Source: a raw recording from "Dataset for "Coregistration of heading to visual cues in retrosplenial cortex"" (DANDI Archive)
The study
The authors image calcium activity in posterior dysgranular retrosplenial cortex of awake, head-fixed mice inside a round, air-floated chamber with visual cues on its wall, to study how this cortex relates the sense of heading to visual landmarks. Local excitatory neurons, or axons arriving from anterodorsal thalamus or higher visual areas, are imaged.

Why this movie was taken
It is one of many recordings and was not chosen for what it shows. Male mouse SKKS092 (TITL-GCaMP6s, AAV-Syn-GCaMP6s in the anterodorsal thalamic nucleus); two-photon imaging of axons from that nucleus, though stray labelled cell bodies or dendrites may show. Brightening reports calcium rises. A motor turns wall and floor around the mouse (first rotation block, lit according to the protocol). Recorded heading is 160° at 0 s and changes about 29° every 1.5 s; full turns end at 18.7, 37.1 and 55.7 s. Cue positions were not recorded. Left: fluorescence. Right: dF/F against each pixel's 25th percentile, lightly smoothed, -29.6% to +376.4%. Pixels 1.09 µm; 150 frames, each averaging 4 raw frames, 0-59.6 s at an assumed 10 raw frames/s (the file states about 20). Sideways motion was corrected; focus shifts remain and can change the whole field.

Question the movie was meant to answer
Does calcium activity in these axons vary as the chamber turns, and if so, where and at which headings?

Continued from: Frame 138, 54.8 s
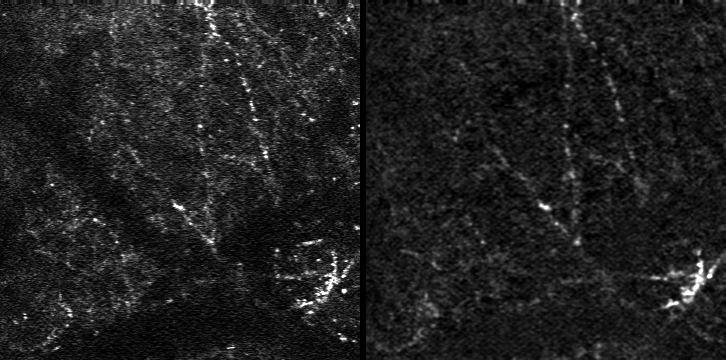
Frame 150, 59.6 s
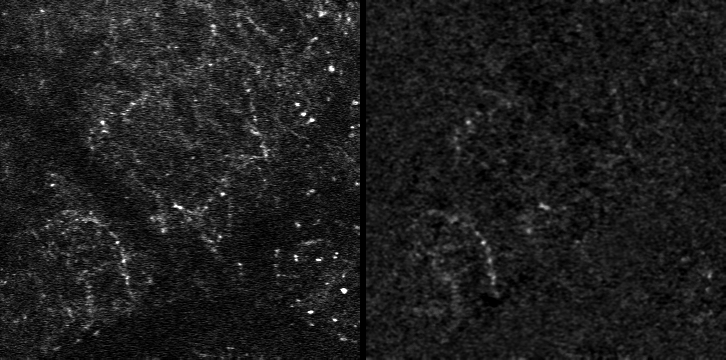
The curved lower-right process and the upper-edge fibre lose calcium signal together again over about 93° of rotation. The curved process stays strong to 55.6 s and drops by 56.4 s, just as right-hand resting boutons come back into view, so part of that step is the plane returning and the extra branches leaving focus. It then fades to almost nothing by 59.6 s while those boutons stay steady, so reduced spiking is likely. The upper-edge fibre lasts to 57.2 s and is faint by 58.8 s; the swelling beside the dark band stays raised longest.

A far lower-left branch is active at 57.2 s, matching about 20.2 s, when it was also active, but not 1.6 or 38.6 s. The lower-left cluster beside it, active at all three of those times, stays at baseline now, as do the upper-right boutons and the central fibre of the start. The cluster therefore breaks its run of near-matching returns. A curved string of boutons and a small arch on the left then brighten from 58.0-58.4 s; they were also raised near this heading at 20-22 s, but at other headings as well.

Across just over three turns, axonal calcium clearly varies, but no arbor followed here fires at one heading on every turn. With focus shifting, this recording cannot establish tuning.

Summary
Axons from the anterodorsal thalamus carry head-direction signals into retrosplenial cortex. Spikes invading an arbor raise calcium in its boutons, which GCaMP6s reports as beads brightening together and then fading with time constants of about 1.3-3 s here. With the head fixed and the chamber turning, visual cues are the main likely source of apparent rotation.

Over just over three turns, activity moved repeatedly between arbors. A first central fibre was active at 0-3 s, weakly near 10 s, and strongly at 39.6-46 s. A different central fibre, about 30 µm away, fired with the right-hand fibre at 12.0 and 34.4 s. The upper-right boutons and lower-left cluster mostly rose together (0-2.4, 6, 16, 20.4, 33.2 and 46.8 s). The upper-edge fibre and curved lower-right process shared episodes around 6, 9-10, 14.4-16.4, 23-25, 30-32 and 54-57 s. A chain at the lower left, a long strand and a right-edge bouton surged as a set at 33.2, 42.4 and 46.8 s. The field was largely quiet from about 49 to 53 s.

Resting boutons and neuropil stayed steady through several of these onsets (20.4, 34.4, 42.4 and 46.8 s), favouring real calcium changes. They changed abruptly around 6.4, 12-13, 15.5, 18.8, 26, 29.2 and 52.4-56.4 s, so depth shifts contaminate events there.

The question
Partly: axonal calcium varies during rotation, in separate arbors across the field, but heading dependence is not established. Some returns fit. The upper-right boutons and lower-left cluster fired near 160-195° on the first two passes (0-2 and 20.4 s), the cluster again at 38.4 s, the first central fibre at 0-3 and 39.6 s, and the large right-hand bouton near 320° at 8.4 and 26.8 s. Each fails on another pass or also fires elsewhere: the cluster is silent at 57.2 s, the first central fibre at 21 s.

Near-matched headings often disagree. Frames at 32.0 and 13.6 s share a heading of about 63° yet show largely different active processes. Those at 41.6 and 59.6 s differ by about 12°, yet only the first has an active central fibre. Overall, activity patterns at the same heading on different turns are not reliably more alike than those at other headings. Weak tuning, drifting tuning or depth shifts could explain this. In other work, head-direction cells anchor to local cues but drift without them (PMC10060160), and in rotated rats visual landmarks stabilised preferred directions (PMC9770022).

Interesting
Separate arbors surge as the same set at 33.2, 42.4 and 46.8 s, at headings near 88°, 264° and 349°, with little background change. They may be one branching axon, co-tuned axons, or arbors recruited by arousal or movement. The 6.0 s surge involves mostly other processes. My confidence in shared spiking is moderate. Pupil and movement recording with a calcium-insensitive structural marker and volumetric imaging would test it.

The second central fibre and the right-hand fibre light together twice, about 75° apart on successive turns. If these axons keep a fixed preferred direction, the internal heading may have slipped relative to the chamber. Confidence is low, with only two strong events. Longer recordings decoding heading from many axons, with lit and dark blocks, would test it.

Along these two fibres, some boutons outlast neighbouring stretches (13.6 and 35.6 s). Calcium entry or clearance may differ between boutons, affecting release. Confidence is low to moderate, since starting brightness and focus also differ. Evoking known spike trains during fast imaging at fixed depth would test it.

Right-hand boutons stay bright in fluorescence but show little dF/F (0.0, 33.2 and 59.6 s). They could be silent, steadily active, indicator-rich or autofluorescent. I am confident of the pattern but not its cause. Spectral imaging, longer recordings and silencing the thalamic axons would separate these.

